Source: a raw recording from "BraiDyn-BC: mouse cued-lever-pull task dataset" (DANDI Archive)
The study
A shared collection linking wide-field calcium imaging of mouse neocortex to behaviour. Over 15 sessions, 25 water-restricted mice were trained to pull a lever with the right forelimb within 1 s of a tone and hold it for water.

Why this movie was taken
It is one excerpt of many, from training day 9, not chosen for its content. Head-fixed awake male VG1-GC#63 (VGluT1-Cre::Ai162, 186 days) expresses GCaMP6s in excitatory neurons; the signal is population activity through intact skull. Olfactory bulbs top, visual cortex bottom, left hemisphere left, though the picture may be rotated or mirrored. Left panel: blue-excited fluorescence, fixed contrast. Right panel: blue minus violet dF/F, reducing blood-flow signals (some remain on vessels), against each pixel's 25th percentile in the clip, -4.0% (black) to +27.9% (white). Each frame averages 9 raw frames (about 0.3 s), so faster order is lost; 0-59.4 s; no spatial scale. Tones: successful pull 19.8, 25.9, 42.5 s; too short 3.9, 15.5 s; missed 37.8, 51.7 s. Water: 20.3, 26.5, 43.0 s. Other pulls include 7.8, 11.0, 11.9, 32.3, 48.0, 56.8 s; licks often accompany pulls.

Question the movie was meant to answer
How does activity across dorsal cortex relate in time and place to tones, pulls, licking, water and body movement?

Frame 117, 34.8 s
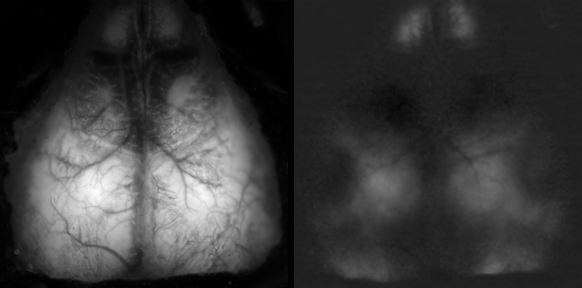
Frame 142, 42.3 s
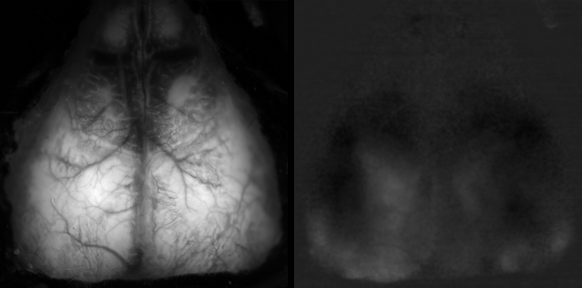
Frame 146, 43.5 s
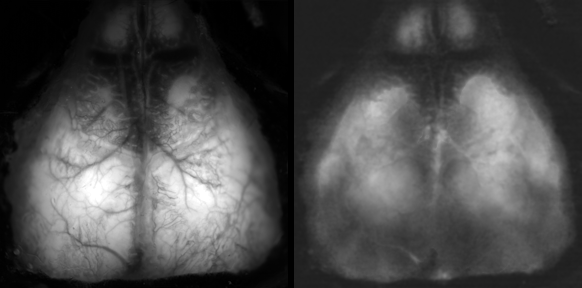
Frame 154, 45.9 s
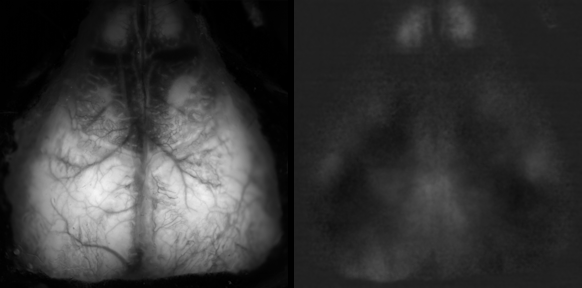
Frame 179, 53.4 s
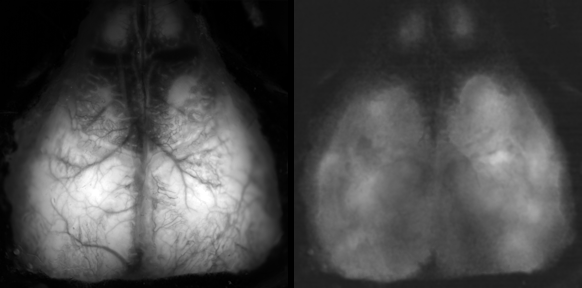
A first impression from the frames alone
A visual-on, limb-off cortical state precedes both missed tones but no successful one. Seen: at 37.2 s left-hand visual cortex is raised while the central-parietal areas are well below baseline, 0.6 s before the first miss. At 50.7 s right-hand visual cortex is strongly active with limb and frontal cortex low, about 1 s before the second miss. Before the hits this state is absent: cortex is nearly flat or faintly parietal at 25.2 s and weakly parietal at 42.3 s, and the notes describe only a faint recovery before 19.8 s. Inference: the state may mark attention turned away from the lever, or limb cortex being disengaged, which would predict a miss. The notes describe the state but do not link it to outcome. Caveats: two misses against three hits, and the same state at 31.8 s comes just before a self-initiated pull, so it does not block movement. A weaker left visual focus also precedes the too-short trial (15.0 s).

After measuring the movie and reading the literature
Visual-cortex flickers in still mice before lever trials
While mice waited for a tone, spots in visual cortex sometimes lit up as limb areas stayed quiet; this came before both missed tones in the clip, but also before 4 of 13 successful trials in six clips from four mice, so it does not by itself mark a coming miss.

What could not be tested comes first: whether a pre-tone visual-over-limb state predicts misses needs all tones of many sessions, with eye position, pupil and matched movement. Only 5 misses, 13 hits and 4 too-short trials in six one-minute clips from four mice were available.

In this task a pull in the waiting interval postpones the tone, so each tone meets a mouse that has been off the lever. In those pauses limb cortex is often near its floor and visual cortex at times lights up in foci, often one-sided. Both pre-miss events in this clip are real: left visual cortex +4-5% before 37.8 s and right visual cortex up to 14.5% before 51.7 s, with limb regions 1-4% below baseline at the peaks. The blue-only signal has the same visual foci, so subtraction did not make them. The below-baseline limb values depend on the percentile reference, and a short excerpt with two misses could show the rule by chance.

The exclusive rule fails. Requiring visual activity above 3%, the pattern precedes 3 of 5 misses, 4 of 13 hits and 1 of 4 too-short trials (Fisher miss v hit p=0.33); outside this clip, 1 of 3 misses and 4 of 10 hits. Pre-hit cases occur in the same mouse a day earlier and in two others. Within this clip 0 of 3 hits meet it, but the first miss (2.6) barely exceeds the first hit (1.8).

The attention reading is not supported. After the first miss limb cortex rose to 14.5% and the mouse licked; after the second, limb cortex stayed flat, then the mouse pulled 1.0 s after the tone. The second could be a slowed response.

Evidence against my null-leaning reading: the mean index is higher before misses (stratified p=0.012-0.052), also in this mouse alone (3 v 6, p=0.024-0.030) and without mouse 122, whose one hit was confounded by licking (p=0.023-0.073). Yet ROIs and index came from this clip; without it p=0.095-0.19, and without mouse 122 as well p=0.19-0.38. A graded effect remains possible.

The likeliest account is recurring visual-cortex activity in a waiting animal in darkness; its cause is untested. The source passages I searched do not compare pre-tone activity by outcome. Pre-stimulus state before misses is known (PMC7758730); a preprint abstract links spontaneous rotational phase to lever pulls (PMC13738511); ongoing activity without effect on detection is also reported (PMC6510533). What is left as new is an unproven graded index.

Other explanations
(1) A graded pre-cue state that delays or lowers responding (about 25%). For: the p values above; unstratified AUC 0.75-0.88. Against: ROIs and index built on this clip's two misses, uncorrected for 6 settings; Fisher p=0.29-0.61 for presence or absence; weak outside the clip. Confound: mouse 122's only hit (3.9 s; lowest index, -13.3) follows licking 0-3.3 s and movement 1.7; dropping that mouse leaves p=0.023-0.073.
(2) Attention withdrawn or limb cortex disengaged (about 5%, a stronger form of 1). For: limb flat for about 1 s after 51.7 s. Against: limb 14.5% and a lick after 37.8 s; a pull 1.0 s after 51.7 s; same state before pulls (31.8 s here; 8 of 13 self-pulls of mouse 122 have pre-pull mean index >5). Attention itself was not measured.
(3) Processing artefact (about 2% for the visual foci). Vessel residue is visible in frames 127 and 177, but the foci are also in the blue-only signal, are not vessel-shaped and change side. Below-baseline limb values depend on the 25th-percentile reference; 0.3 s averaging hides order; the excerpt supplies only 2 misses, so chance selection of the clip could produce the apparent rule.
(4) Eye movement, stray or leaked light (cannot tell; a possible cause within the best explanation). Darkness and the light shield argue against light, not eye movement.

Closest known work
Nearest with a result I could check in the text: PMC7758730 (opened by keyword). Higher 3-6 Hz power precedes Miss than Choice trials, globally and most in somatomotor cortex, also in an auditory task. Same: widefield, pre-stimulus state, misses. Differs: oscillatory power, not a visual-over-limb level; 0.3 s frames cannot measure 3-6 Hz.
Nearest in question: PMC13738511 / PMC13746218 (opened, only abstracts served; preprints). Phase of a spontaneous rotational mode at the cue predicts whether mice pull the lever, in cortex-wide calcium imaging. Differs: a low-dimensional phase; abstract names neither the dataset nor a visual-limb map.
PMC6510533 (opened by keyword): pre-stimulus activity in still mice is largely bilateral, less so in monocular V1; ongoing fluctuations did not affect detection. Differs: visual task, other index.
PMC9534749 (not opened, abstract in search): strong non-visual saccade input to mouse V1, a candidate cause. PMC7142160 (not opened, abstract): texture task in the dark, association cortex suppressed early in trials.
Left as new: only a possible graded visual-over-limb index before tone misses, not established here.

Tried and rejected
Averaged and max-of-sides indices; windows 0.3-3 s; ROI jitter. Subtraction artefact as source of the visual foci: rejected by the blue-only panel. Pooled rank tests (p=0.01-0.12) replaced by mouse-stratified permutation. My looser criterion did not require visual activity above zero: it counted the mouse 87 miss at 38.1 s and the mouse 125 hit at 17.1 s, where cortex was mainly dark; both drop out at visual >3%. The earlier statement that movement is matched holds only for this clip's 2 s load-sensor bins (0.1, 0.2 before misses; 0.1, 0.2, 0.4 before hits). Other-mouse ROIs were placed by eye, not atlas-registered. p values are uncorrected.

